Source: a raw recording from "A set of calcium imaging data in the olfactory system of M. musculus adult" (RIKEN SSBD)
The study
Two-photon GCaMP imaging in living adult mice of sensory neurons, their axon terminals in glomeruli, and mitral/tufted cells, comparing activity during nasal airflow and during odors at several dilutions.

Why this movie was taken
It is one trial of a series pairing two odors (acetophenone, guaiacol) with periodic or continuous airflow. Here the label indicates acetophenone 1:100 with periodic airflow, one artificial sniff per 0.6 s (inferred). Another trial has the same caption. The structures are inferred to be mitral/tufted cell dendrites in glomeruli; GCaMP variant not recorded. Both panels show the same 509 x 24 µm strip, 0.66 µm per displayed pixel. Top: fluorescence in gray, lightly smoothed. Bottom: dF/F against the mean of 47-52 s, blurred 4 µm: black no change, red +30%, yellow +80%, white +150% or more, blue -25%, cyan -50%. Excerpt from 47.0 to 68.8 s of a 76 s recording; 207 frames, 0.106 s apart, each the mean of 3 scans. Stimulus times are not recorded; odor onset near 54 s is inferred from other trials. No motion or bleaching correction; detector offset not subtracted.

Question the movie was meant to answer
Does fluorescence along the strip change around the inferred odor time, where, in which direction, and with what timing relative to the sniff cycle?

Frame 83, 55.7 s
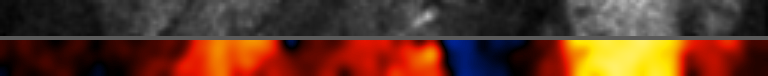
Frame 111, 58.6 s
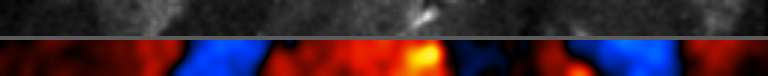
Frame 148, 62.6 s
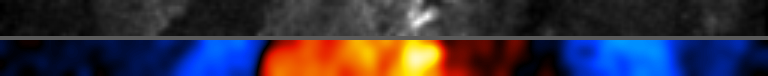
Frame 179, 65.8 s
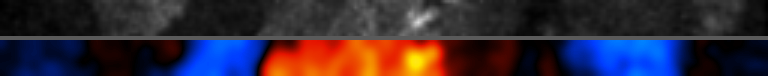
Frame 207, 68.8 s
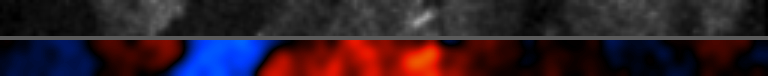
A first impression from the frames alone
One silenced tuft regains its rhythm in growing steps while the other stays flat. Both tufts gave the strongest early responses and both went low. From about 66 s the large tuft's peaks climb from below its mean to about 65-70% above over five cycles, according to the notes, and the sheets show its low state fading by 68.2-68.8 s. The domain beside the far-end tuft remains about 25-30% low. Relief of sensory neuron adaptation or depolarization block as odor clears is plausible, with the second glomerulus needing a lower concentration. The large tuft rises together with mid-strip, so rhythmic inhibition from mid-strip is a poor explanation. A slowly decaying tonic inhibition is still possible.

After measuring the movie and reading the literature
One silenced glomerulus restarts on a new beat
In both of two trials with a strong odor and pulsed airflow, one of two silenced patches of olfactory bulb dendrites came back in growing pulses several seconds after the odor apparently ended, in step with an active neighbour and not on its old airflow beat, while the other stayed silent.

Two domains of presumed mitral/tufted dendrites react most strongly to acetophenone and then go dark, losing baseline brightness and nearly all sniff-linked ripple while other tufts keep pulsing. The first reader said one returns in growing steps from about 66 s and the other stays low. That is correct. The large tuft lies at -29% until about 64.6 s, then its cycle peaks climb to +64%; the other domain stays near -25%. The replicate shows the same about a second later, so 2 of 2 periodic acetophenone trials. With continuous airflow (one trial) the large tuft recovers only partly, without rhythm, and slips back. Guaiacol at 1:1000 silences neither domain, in 3 of 3 trials.

Averaging three scans, the color projection or the excerpt did not create this. The raw gray panel shows it, neighbours are stable, and sampling alone spreads constant peaks by at most half. The excerpt does hide any later recovery of the second domain. A lower baseline in trial 51 may inflate its percentages.

The tuft does not regain its old rhythm. Before odor it trails mid-strip by 0.20 s and sits near the airflow-locked far tuft. On return it nearly coincides with mid-strip and is half a cycle from the far tuft, in 2 of 2 trials. After guaiacol the old phases persist (one periodic trial).

The cause is untested. I favor failure of sensory drive by overload or adaptation, recovering with time as odor clears. Published imaging shows more adaptation of glutamate input at high concentration and calcium suppression nearly always matched by glutamate suppression (PMC8059884). Three things limit this. There is no input imaging, dilution series or stimulus trace. Mid-strip's post-odor pulses fall at a different phase from those during odor, so leftover odor cannot simply be arriving as before. And under continuous flow recovery began at about the same time without any pulses, which a pure concentration threshold does not predict. Slow inhibition remains a real rival. Inhibition from mid-strip is unlikely, because in the continuous trial mid-strip is quiet while both domains stay low.

The record has no paper text, and the probable source, Iwata et al. 2017, could not be opened, so whether it plots these traces is unknown. Adaptation and non-monotonic output are known (PMC8059884, PMC11908152). What is left as possibly new is the staged restart at a new phase, counted in two trials of one strip.

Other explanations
1. Slowly decaying inhibition (tonic, GABA-B, intraglomerular or presynaptic): about 30%. Nothing in these data excludes it, and the smooth partial recovery in trial 50 suits it. PMC8059884 found mitral/tufted suppression nearly always matched by reduced glutamate, which still allows presynaptic inhibition.
2. Ongoing lateral inhibition from mid-strip: about 4%. In trial 50 mid-strip is below baseline after 61 s while both domains stay low for over 3 s; in 2 of 2 periodic trials the large tuft rises in phase with mid-strip.
3. Depolarization block of mitral/tufted cells themselves: about 7%. Calcium below baseline speaks against it, not decisively.
4. Post-odor pulses as rebound or release from inhibition rather than residual odor: about 6%. The half-cycle phase shift would fit; the absence under continuous flow does not separate it.
5. Artefact: about 2%. Return of the ordinary airflow rhythm: about 1%, wrong phase and too large.

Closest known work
Nearest: PMC8059884 (opened): glutamate input to mitral/tufted dendrites adapts more at the highest concentration, and calcium suppression is nearly always accompanied by glutamate suppression. Same: strong odor, loss of input, lower output. Differs, and left as new: a delayed growing restart at a different phase in one of two silenced domains; not in the passages I read.
PMC11908152 (opened): increasing-then-decreasing concentration responses of mitral/tufted glomeruli, explained by inhibition. Same: strong odor can lower output in sensitive glomeruli. Differs: a concentration series, not recovery.
PMC5517565 (opened): input versus output over concentration. PMC6597857 (opened): artificial-inhalation dynamics and phasic suppression. PMC6045664 (opened): 2 s odors used to prevent adaptation at strongest concentrations. PMC5890244 (opened): M72 sister cells, first sniff only to avoid adaptation. PMC3626767 (opened): retronasal glomerular input, relevant to odor arriving on reverse flow. PMC12236928 (opened): no match for offset or adaptation terms. All were read as passages, not in full.

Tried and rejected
Clipping of the low state. Spill-over from mid-strip as the cause of the large tuft's return: mid-strip falls while the tuft rises. Gray amplitudes as true dF/F: about twofold too large. Return of the original rhythm: wrong phase. Mid-strip inhibition: trial 50. Sampling beats: up to 50% peak spread, too small. Phase shift as a general after-effect of odor: absent after guaiacol. Not resolved: the large tuft's baseline fluorescence was lower in trial 51 (37.8 gray) than in trial 50 (46.8) or the guaiacol trials (51.9-55.6), so carry-over from earlier trials may inflate percent values in trial 51.

